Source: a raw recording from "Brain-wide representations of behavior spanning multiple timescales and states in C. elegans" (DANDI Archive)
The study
The authors record calcium across the head neurons of freely crawling adult C. elegans together with locomotion and feeding, and ask how neurons represent behaviour, over which timescales, and how this depends on the animal's state. Some animals received a heat pulse.

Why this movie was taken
It is a baseline recording of one young adult (NeuroPAL strain SWF702), with no stimulus. Nuclei carry a green calcium indicator (GCaMP, brighter with calcium) and calcium-insensitive red proteins. Left: GCaMP as recorded, turning with the head. Top right: GCaMP centred and rotated to hold the head roughly still. Bottom right: red markers, aligned alike; changes shared with this panel are motion or focus. Neurons are not identified; the picture may be rotated or mirrored. One volume per 0.6 s; 100 frames, 0 to 59.55 s, excerpted from volumes 543-642 of 1600. Displayed pixels are 0.36 µm. Maximum projection over depth merges overlapping nuclei; lightly smoothed, fixed contrast per channel, no bleaching correction; fast movement smears nuclei. A separate camera scored reversals (backward crawling) at 3.0-6.6, 15.0-24.1 and 38.5-59.0 s, and pumping at 1.6-2.5 per second (6 s means).

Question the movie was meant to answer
Which nuclei, if any, change in GCaMP brightness independently of the red channel, when, and how does this relate to crawling direction and feeding?

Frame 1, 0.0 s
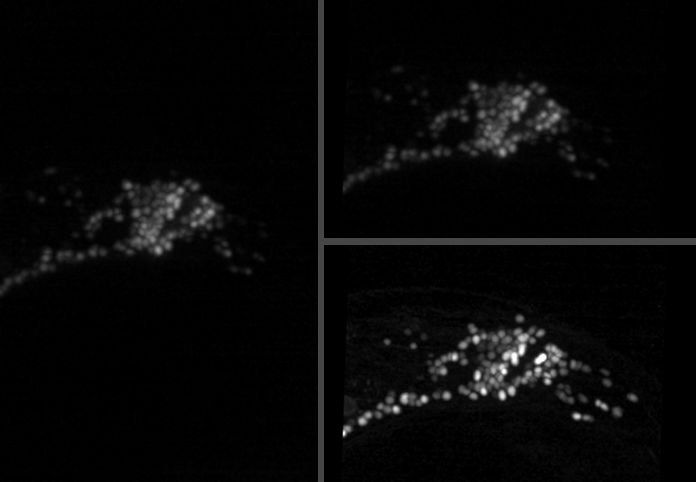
The head nervous system of an adult worm is caught during forward crawling, about 3 s before the first scored reversal. Its neurons pack into ganglia around the nerve ring, the main synaptic neuropil. Probably the dark oblique gap between the dense cluster and the smaller group beside it is that neuropil, since it lacks nuclei. The single file of nuclei trailing away fits the ventral cord, which would put the nose at the opposite end, where nuclei are sparse.

From other work, interneurons such as AVB and RIB are active in forward crawling, while AVA, AVE and RIM rise in reversals and drive or accompany motor neuron switching. A separate pharyngeal circuit paces feeding. Calcium entering a depolarised neuron reaches the nucleus, where GCaMP reports it with some lag, smoothing activity over seconds; individual pumps at about 2 per second would not be resolved at 0.6 s per volume.

At this moment GCaMP is moderate across most ganglion nuclei, with no cell standing far above the rest. Several nuclei toward the nose are clear in the red markers but faint in GCaMP, which could mean low calcium or low expression. One frame cannot separate these; the coming reversals test which nuclei change alone.

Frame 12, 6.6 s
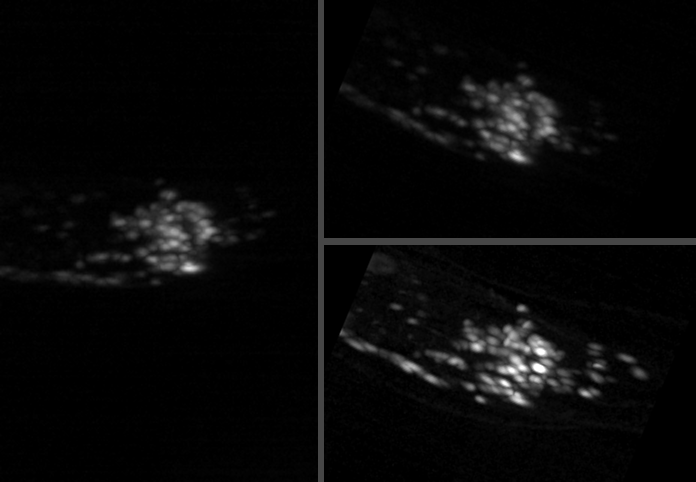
The worm makes its first reversal, and a local calcium rise develops during it. At the 3 s onset one nucleus on the cord-side edge of the main ganglion cluster is only marginally the brightest in GCaMP, level with its earlier value. It begins to climb by 4.2 to 4.8 s, within 2 s of backing up, peaks near 6.0 s at roughly 1.7 times its starting brightness, and is still the brightest in the head as the reversal ends at 6.6 s. Its signal in the red markers is fairly strong but nearly steady, so smear and overlap cannot easily explain the climb, though bunching may inflate the peak. A dimmer nucleus lies just noseward.

If the cord side is ventral, a reversal-active neuron such as AIB would fit a rise that starts with backing. In other work RIV and SMDV activate as reversals give way to turns (PMC7338056, PMC11326294), so a turn-related neuron remains possible.

Meanwhile the body bend inverts, the cord passing from the inside of the curve to the outside. The neuropil gap closes in both channels, so that reflects bending or rolling, not activity. Nose-side nuclei remain dim in GCaMP throughout.

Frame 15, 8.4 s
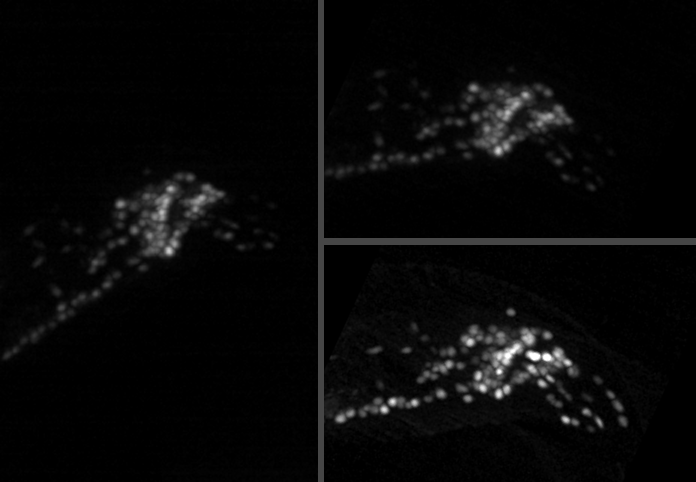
The worm has resumed forward crawling and swings its head sharply toward the cord side. At 7.2 s the nose-side nuclei still curve away from that side; by 7.8 s they cross over, and by 8.4 s they hook round it in both channels. The calcium rise in the cord-side spot comes before this bend. By 7.2 to 8.4 s it has come partway down from its 6.0 s peak, yet it remains the brightest nucleus in GCaMP and well above its level before the reversal. In the red markers it is fairly bright but matched by others.

Both readings survive one event. If the cord is ventral, RIV or SMDV would excite ventral neck muscle and reorient the animal after backing up. A reversal neuron such as AIB, rising during the backing and then decaying through slow GCaMP, would show the same order.

The neuropil gap reopens in both channels, so it reflects posture. Nose-side nuclei look more distinct in GCaMP, but they sharpen in red too, giving no clear evidence of activation.

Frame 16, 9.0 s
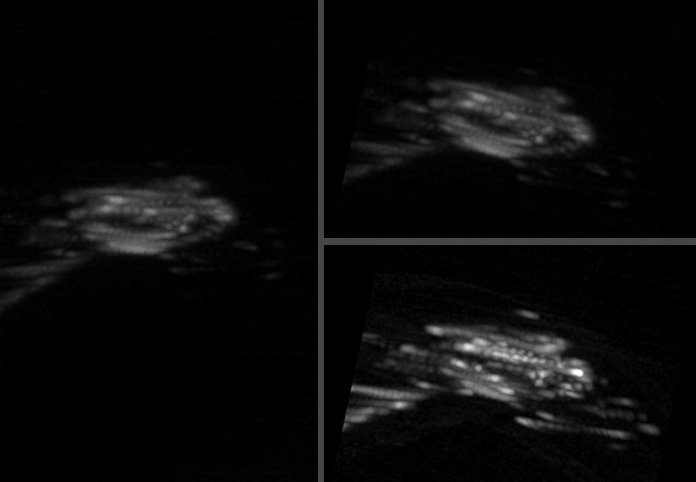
The head now moves so fast that its nuclei travel a visible distance while a single volume is being collected. The ganglion and cord nuclei draw out into beaded streaks in both GCaMP and the red markers, probably because each depth slice catches the same nucleus a little further along. The streaks run roughly nose to tail, as expected if the worm is surging forward after its bend (forward crawling is scored here), though a tracking-stage correction could add to them or produce them. The nose-side nuclei still lie toward the cord side, so the head bend has not clearly reversed.

The general GCaMP dimming is therefore not a fall in calcium: smear spreads each nucleus's light, and the red markers blur too. The cord-side spot no longer separates from its neighbours, so this frame cannot show whether the turn-related candidate has continued to decay. A sharper volume is needed to judge that.

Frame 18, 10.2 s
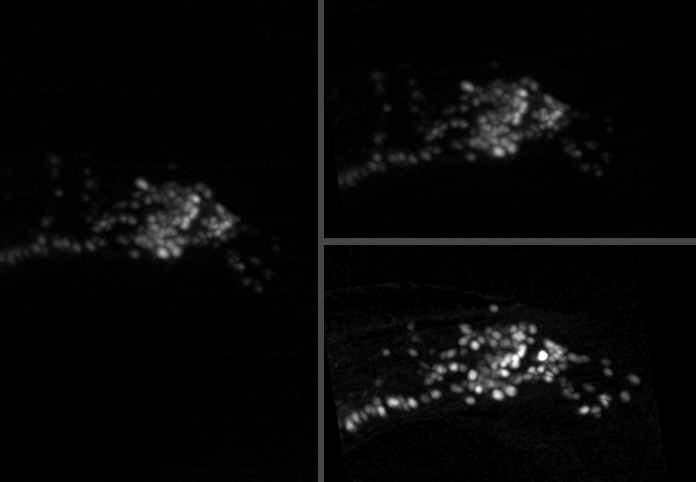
The worm keeps bending its head toward the cord side as it crawls forward. Its nuclei are sharp again by 9.6 s, so the smear at 9.0 s was a brief burst of movement. By 10.2 s the nose-side nuclei hook more steeply toward the cord side, in both channels, so neck muscle on that side is probably still contracting. If that side is ventral, the worm is holding or deepening a ventral head bend.

The cord-side cell has not fallen silent. It is still the brightest nucleus in GCaMP, with a dimmer neighbour just noseward, but it slips by about a tenth between 9.6 and 10.2 s. Both are fairly bright in the red markers, the tailward one more so, and expression explains their difference. A slow decay after the reversal explains this at least as well as renewed activity of RIV or SMDV during the bend.

A second nucleus, on the neuropil's rim at the side away from the cord, meanwhile brightens by about a fifth while its red signal stays modest. It could be a forward- or bend-related neuron. The brightest red nucleus, just noseward of the neuropil gap, is ordinary in GCaMP, showing that red brightness does not simply predict the calcium signal.

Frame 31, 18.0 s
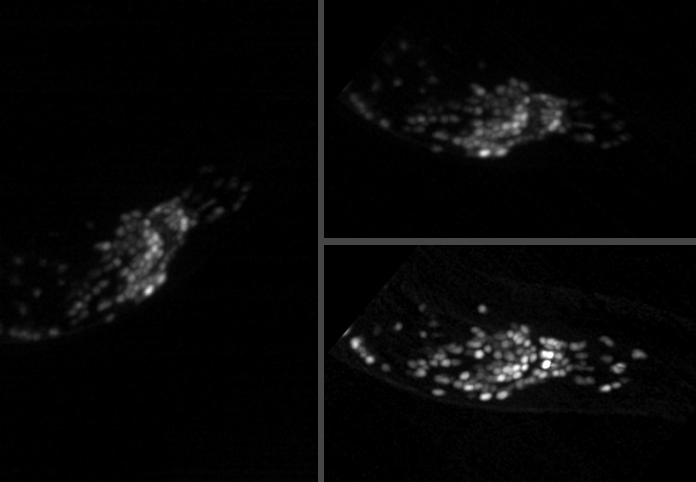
The worm stays in forward crawling until 15.0 s, then reverses. About 3 s into that second reversal, calcium has risen again in the nucleus on the cord-side edge of the ganglion. It settles to its starting level by 12.6 to 15.0 s, edges up at 15.6 to 16.2 s, just after the onset, and by 18.0 s is about one and a half times brighter, the brightest GCaMP nucleus in the head, with steady red signal. Its noseward neighbour is dimmer in both channels, so that difference is largely expression; it is only beginning to rise. Volume 16.8 s is smeared.

Brightening from the start of two reversals favours a reversal-active cell. If the cord is ventral, AIB, which ramps during reversals in other work (PMC7338056), is plausible; RIV or SMDV remain possible. Bending is a confound: the cord again lies outside the curve, as at 6.6 s.

Before the reversal a different cell takes the lead. The nucleus on the neuropil rim away from the cord peaks in GCaMP at 11.4 s, during the cord-side bend, and falls by about a third by 14.4 s without a matching fall in red, so it may be a forward- or bend-related neuron. Nose-side nuclei stay dim, giving no visible feeding signal.

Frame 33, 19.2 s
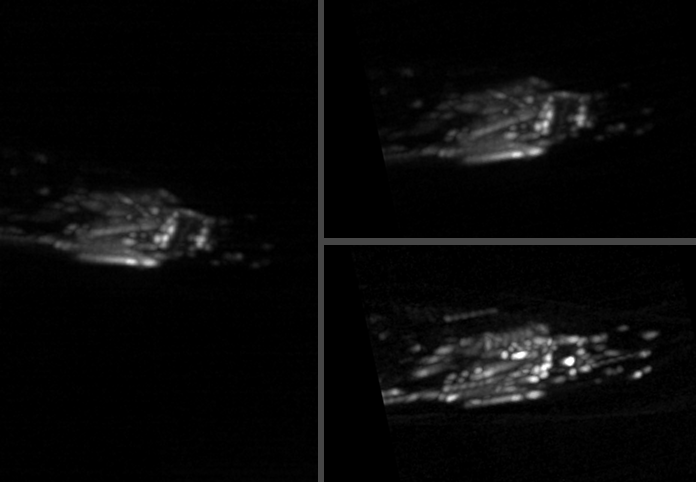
The worm is still backing up, and its body straightens: the cord-side curve of 18.0 s is almost gone by 19.2 s in both channels. This probably reflects the body wave passing through the neck as muscle activity on the two sides alternates. At 19.2 s some ganglion nuclei are long streaks while those bordering the neuropil gap stay sharp, so a brief jerk of the worm or tracking stage probably coincided with only some of the depth slices.

Calcium in the cord-side neuron is still climbing. At 18.6 s it is about a tenth brighter in GCaMP than at 18.0 s, with no change in red. Its noseward neighbour also gains, by about a sixth, with almost steady red signal; it looks dimmer chiefly because it expresses less of both proteins. At 19.2 s this region stays among the brightest even when drawn out, but the two cells can no longer be compared. Activity that grows as the bend is lost leans towards a reversal-related cell such as AIB over one following posture. No feeding-related change is evident.

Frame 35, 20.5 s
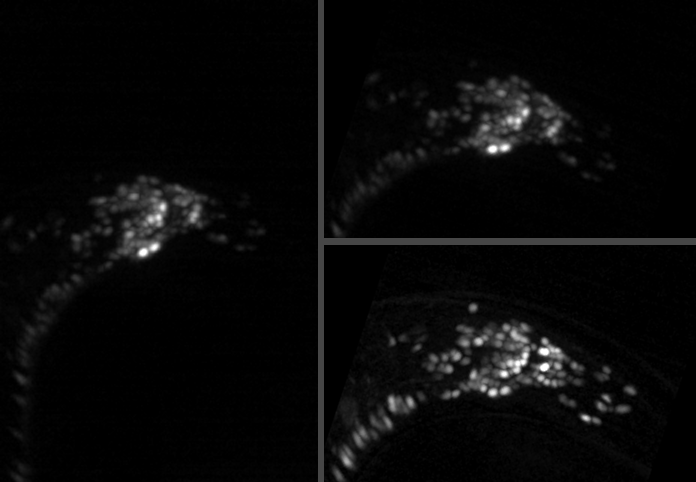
The worm is still reversing, and its neck and anterior body now bend strongly toward the cord side. The cord, outside the curve at 18.0 s and nearly straight at 19.2 s, lies along the inside by 20.5 s in both channels, so muscle on that side has probably contracted as the backward wave passes.

The cord-side neuron stays bright in GCaMP through this inversion, which weakens the idea that it merely follows posture. Its noseward neighbour climbs by more than half between 18.6 and 20.5 s, while its red signal gains little, so calcium has risen in this second cell too. Clipping now flattens the tailward one and hides the remaining difference. They might be a left-right pair such as AIB, or two different neurons.

A group of central ganglion nuclei beside the neuropil gap is recruited as well, to roughly twice its brightness at the start of the reversal although red there is not much changed. In other work AVA, AVE and RIM are active during backing alongside AIB (PMC7338056), so these may be such cells. Cord nuclei remain dim in GCaMP despite clear red signal, as do nose-side nuclei, so neither motor nor feeding activity can be read there.

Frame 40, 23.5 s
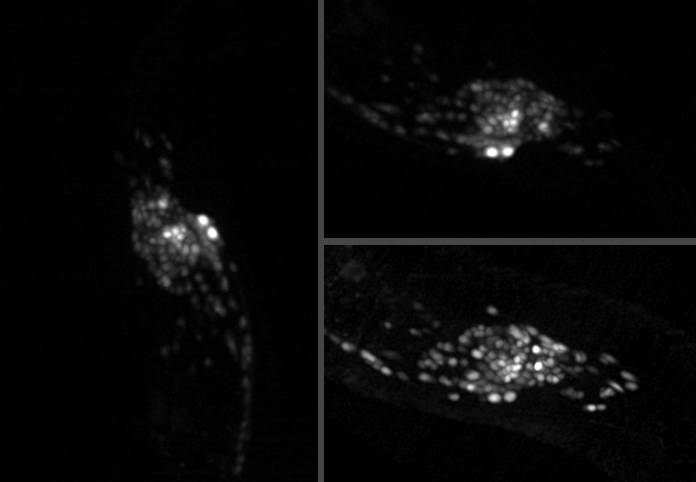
Calcium in the reversal-related neurons builds further as the second reversal nears its scored end at 24.1 s. By 21.7 s the cord-side pair outshines every other head nucleus in GCaMP, and by 23.5 s more of each nucleus reaches the display limit, while their red signal stays flat, so focus cannot explain it. Clipping hides the true peak and any difference between them. The central nuclei beside the neuropil climb too, ending at slightly more than twice their brightness at the reversal's start, again without a matching gain in red. The rest of the ganglion does not brighten, so this is a selective set of cells.

Over the same 3 s the neck swings from bending toward the cord side, through straight, to bending away, with the cord outside the curve again by 23.5 s. Rising calcium through this second inversion further weakens the posture explanation. A build-up across the reversal fits AIB, which ramps in just this way in other work, whereas RIV there rises just before a turn (PMC7338056). The central cells could be AVA, AVE or RIM.

Nose-side nuclei stay dim, giving no feeding signal.

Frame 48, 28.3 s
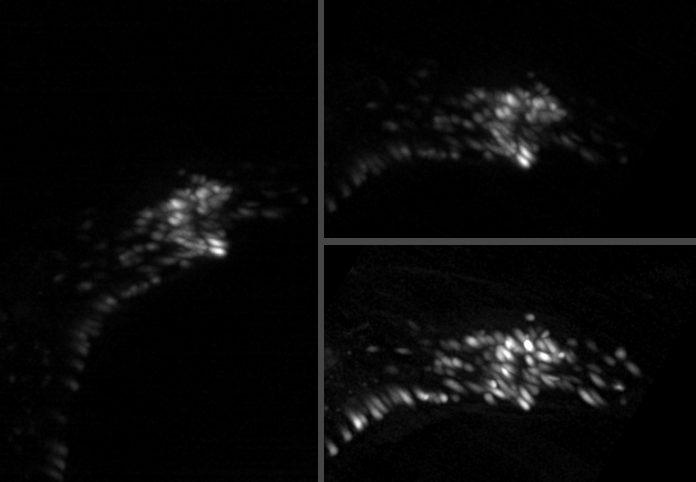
The worm switches from reversing to forward crawling at 24.1 s and reorients toward the cord side, while calcium in the reversal-related neurons declines over seconds. At 24.1 s the nose-side nuclei hook that way, and by 25.3 s the cord is moving to the inside of the curve. The bend deepens through 27.7 s, swinging the head well away from its earlier heading.

The pair is intense through about 25.3 s and visibly weaker by 27.1 to 27.7 s, without matching fading in the red markers, so calcium is falling. The central nuclei beside the neuropil fade in parallel, by about a sixth, again without fading in red. That cells in two places decay together suggests a shared reversal state ending, with GCaMP's slow decay adding to the tail. Smear at 28.3 s prevents a reliable comparison.

Activity again precedes a cord-side bend, as after the first reversal, so RIV or SMDV stay possible if that side is ventral. In other work, however, RIV rises just before the turn and decays before it ends (PMC7338056); build-up through a 9 s reversal fits AIB better. Cord nuclei become more prominent at 28.3 s in both channels, giving no evidence of motor activation. Nose-side nuclei still show no feeding signal.

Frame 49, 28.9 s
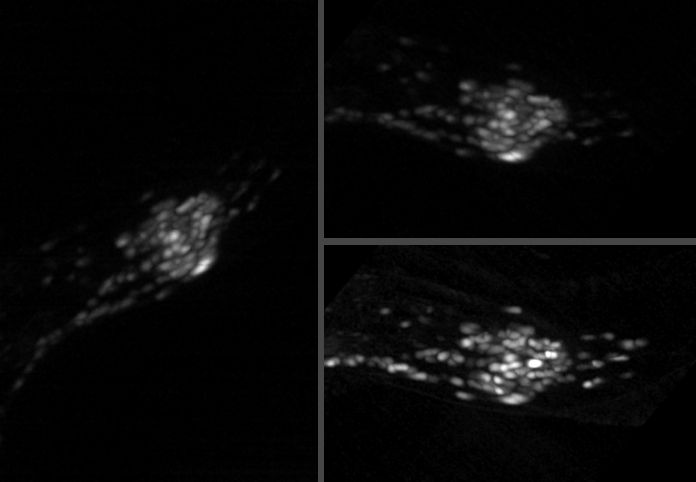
The worm ends its cord-side head bend as it crawls forward, and its head swings back toward the opposite side. In both channels the nose-side nuclei, which pointed toward the cord side at 28.3 s, now lie nearly straight or slightly away from it. The neck is close to straight, and the cord-side curve persists only farther back. This fits a forward wave, in which the earlier bend passes tailward while opposing neck muscle probably contracts. The neuropil gap closes in both channels, again as posture changes.

The bright pair has merged into one elongated spot that is still the brightest in GCaMP. Its red signal is also fairly bright there, so overlap adds to it, but the brightest red nucleus remains ordinary in GCaMP. Calcium in the pair is therefore probably still raised nearly 5 s after the reversal, though whether it is still falling cannot be judged. Persistence could be slow indicator decay and does not separate AIB from RIV or SMDV. No feeding signal appears in the nose-side nuclei.

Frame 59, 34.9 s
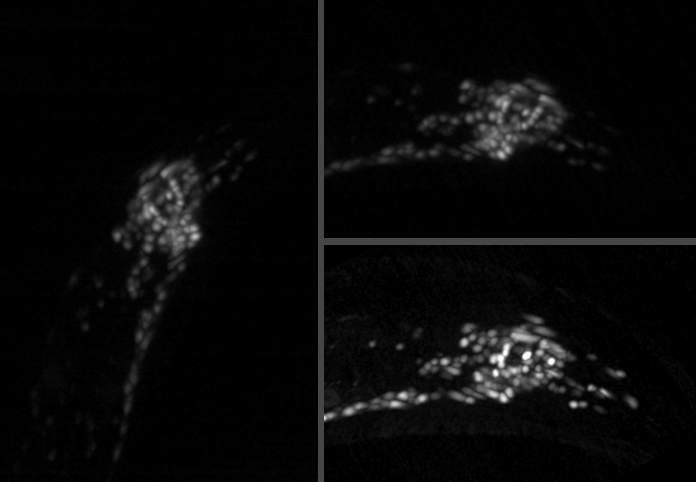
The worm completes about half a forward body wave while calcium in the cord-side pair decays towards the ganglion's general level. The pair, merged at 28.9 s, separates by 30.1 s and is still the brightest in GCaMP through 31.9 s. At 34.9 s it barely exceeds its neighbours, though red signal there is unchanged. The excess halves about every 3 to 4 s. The central nuclei beside the neuropil, brightened by the same reversal, also sink towards their resting level over these seconds, so the whole reversal-related set is switching off together.

The neck meanwhile passes from bending away from the cord side at 30.1 s, through nearly straight, to a cord-side bend at 34.9 s, without the pair rising again. This weakens a general head-bend role, as expected of SMDV if that side is ventral. Build-up during reversal and slow decay in forward crawling favour AIB; RIV, linked elsewhere to post-reversal turns, remains possible.

The nuclei rearrange around the neuropil gap in both channels, indicating bending or rolling. No forward-active neuron clearly stands out, and nose-side nuclei show no feeding signal.

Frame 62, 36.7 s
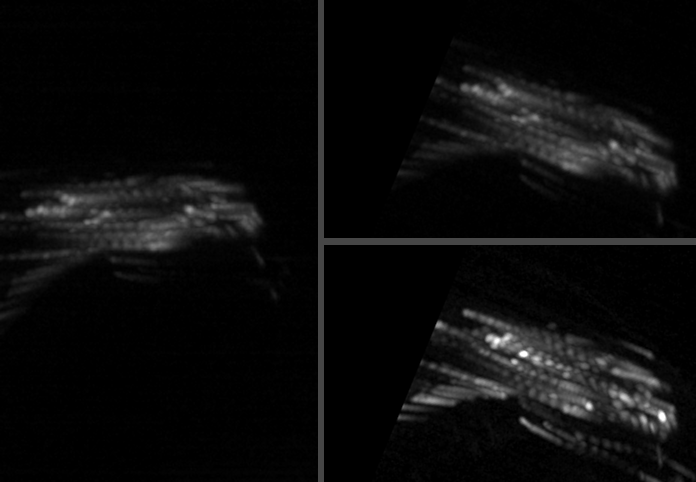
The worm, still scored as crawling forward, deepens its head bend toward the cord side, and the cord-side pair shows no new calcium rise. From 34.9 to 36.1 s the nose-side nuclei hook more steeply that way in both channels, probably as neck muscle there shortens. The pair's GCaMP stays only slightly above its neighbours, although nuclei at that site remain clear in red. A strong bend without reactivation further weakens SMDV, if that side is ventral, and a simple posture signal. The near-resting level makes the reversal scored at 38.5 s a useful test of whether the pair rises with backward crawling.

At 36.7 s long, parallel streaks in both channels show the head shifting tens of micrometres during one volume, probably through a stage correction, a rapid surge or both. The weaker GCaMP there cannot be read as falling calcium. Before the smear, nose-side nuclei give no feeding signal.

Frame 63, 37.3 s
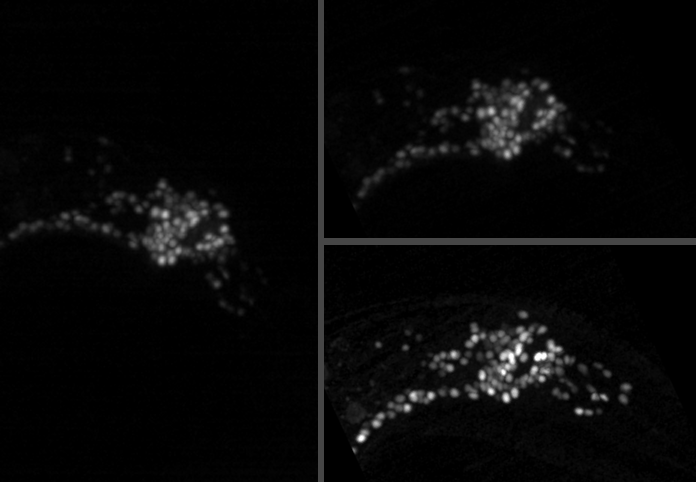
The worm still holds its bend toward the cord side about 1.2 s before the next scored reversal, and the cord-side pair remains near its resting calcium level. With the nuclei sharp again, the cord lies along the inside of the curve and the nose-side nuclei hook the same way in both channels, so neck muscle on that side is probably still shortened. At the pair's site GCaMP is only slightly above neighbouring nuclei, and red is also strong there, so expression could explain that small excess. A sustained bend without a calcium rise again argues against a simple posture signal.

Most of the ganglion is fairly even in GCaMP, confirming that the weaker signal at 36.7 s was smear. One nucleus near its middle, weak in the red markers, is nevertheless slightly brighter than the pair. It may belong to forward crawling, to the bend or to the coming reversal, or simply be a strong GCaMP expresser uncovered by this posture; one sharp volume cannot tell. The brightest red nuclei, just noseward of the neuropil gap, are ordinary in GCaMP. Cord nuclei are distinct in both channels, giving no evidence of motor activation, and the faint nose-side nuclei show no feeding signal.

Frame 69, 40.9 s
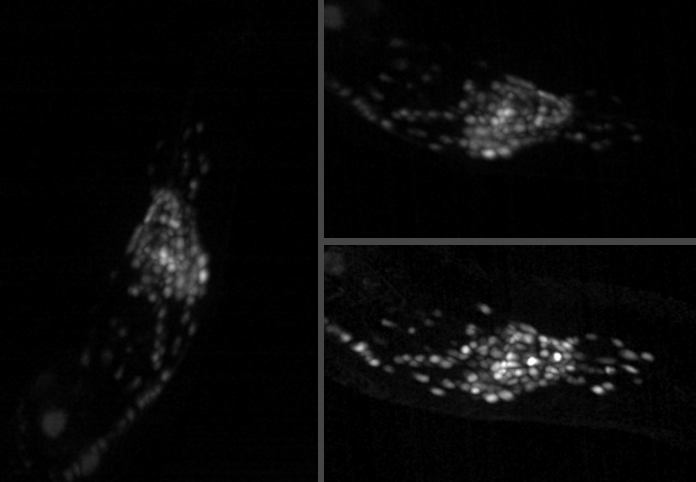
The worm begins its third scored reversal at 38.5 s, and a calcium pulse appears in cells outside the brain. Two large round bodies behind the head, much wider than neuronal nuclei, shine in GCaMP at 39.1 to 40.3 s, about six to nine times brighter than such bodies looked whenever they were in view before. Their faint red signal is no stronger than before, so this is a calcium rise rather than focus. It is already fading at 40.9 s. Size, place and synchrony suggest nuclei of the most anterior intestinal cells. In other work an intestinal calcium wave starts the defecation cycle about every 50 s (PMC10349088). Coelomocytes are a less likely alternative.

In the ganglion the cord-side pair's tailward cell stays near rest through 39.7 s and is slightly brighter at 40.3 to 40.9 s, about 2 s after the onset; the central nuclei start up at the same time. Red shows no matching jump. This third rise with backing favours a reversal-related cell such as AIB if the cord is ventral.

The neck inverts again, the cord passing from inside the curve, through nearly straight, to outside by 40.9 s. The rise begins with that inversion, so this onset alone cannot exclude posture. Nose-side nuclei give no feeding signal.

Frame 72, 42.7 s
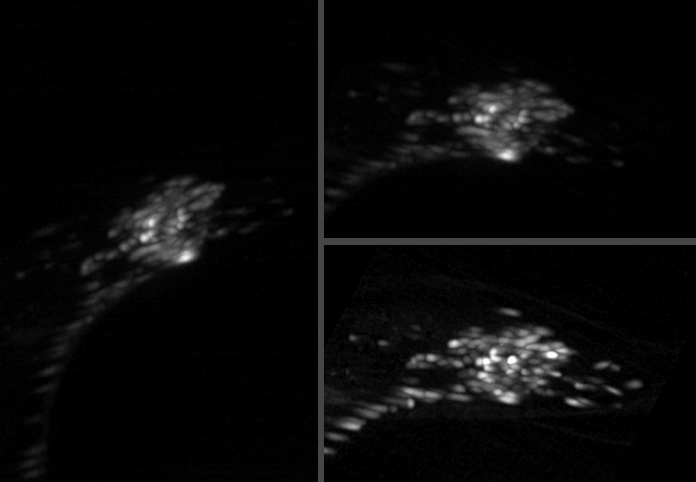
The worm continues its third scored reversal, and calcium in the cord-side pair rises while the neck bend inverts. By 42.1 s both nuclei are bright and still separate, the tailward one up by nearly half and the noseward one by about a third from their levels at the reversal's onset. The tailward cell looks brighter throughout, but it is also brighter in the red markers and before reversals, so that difference is mostly expression; the two climb together, as a left-right pair would.

At 42.7 s the pair merges into one intense spot, and overlap as the cord side shortens probably explains part of that jump. The cord passes from outside the curve, through nearly straight at 42.1 s, to inside by 42.7 s, consistent with a backward wave passing through the neck. Signal that grows across this inversion again favours a reversal-related cell such as AIB over a posture signal.

Two central ganglion nuclei rise as well, to about one and a half times their level at onset, without a gain in red that would explain it, as expected of reversal interneurons such as AVA, AVE or RIM. The large bodies behind the head are almost dark in GCaMP again by 42.7 s, so the probable intestinal calcium pulse has passed. Nose-side nuclei show no feeding signal.

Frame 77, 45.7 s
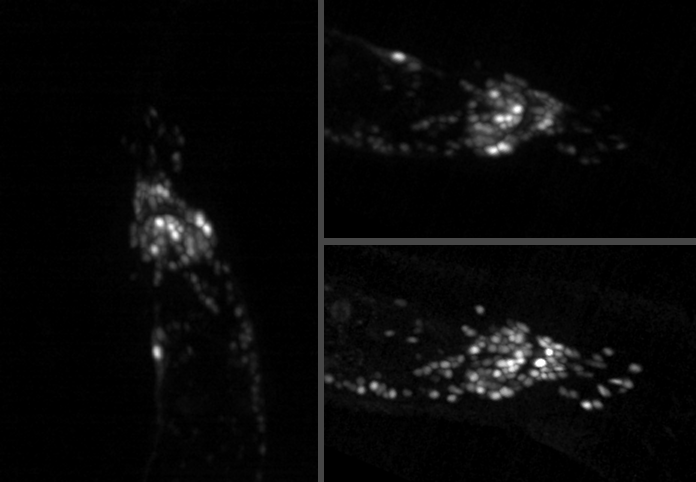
A single cell behind the ganglion, on the side away from the cord, abruptly fills with calcium during the ongoing reversal. Barely visible in GCaMP at 42.7 s, it rivals the brightest neurons by 43.3 s and stays bright through 45.7 s, while the red signal at its position remains faint. Smear at 42.7 s may exaggerate the jump, but cannot easily explain it alone. Tapering processes become visible, one running tailward. The flash follows the pulse in the probable intestinal nuclei by 3 to 4 s. In other work the head mesodermal cell, a non-neuronal cell with processes along the dorsal and ventral neck, spikes about 3 s after the intestinal calcium wave and drives the anterior contraction of defecation (PMC10349088). Sequence, position and shape make this cell the best guess; no contraction is evident, and a dorsal neuron is not excluded.

The cord-side pair stays bright as the neck straightens and the cord moves slightly outside the curve, again supporting a reversal signal. Several central ganglion nuclei now stand out more clearly, close to twice their level at the reversal's onset with no matching rise in red, so reversal interneurons such as AVA, AVE or RIM are probably active too. Nose-side nuclei show no feeding signal.

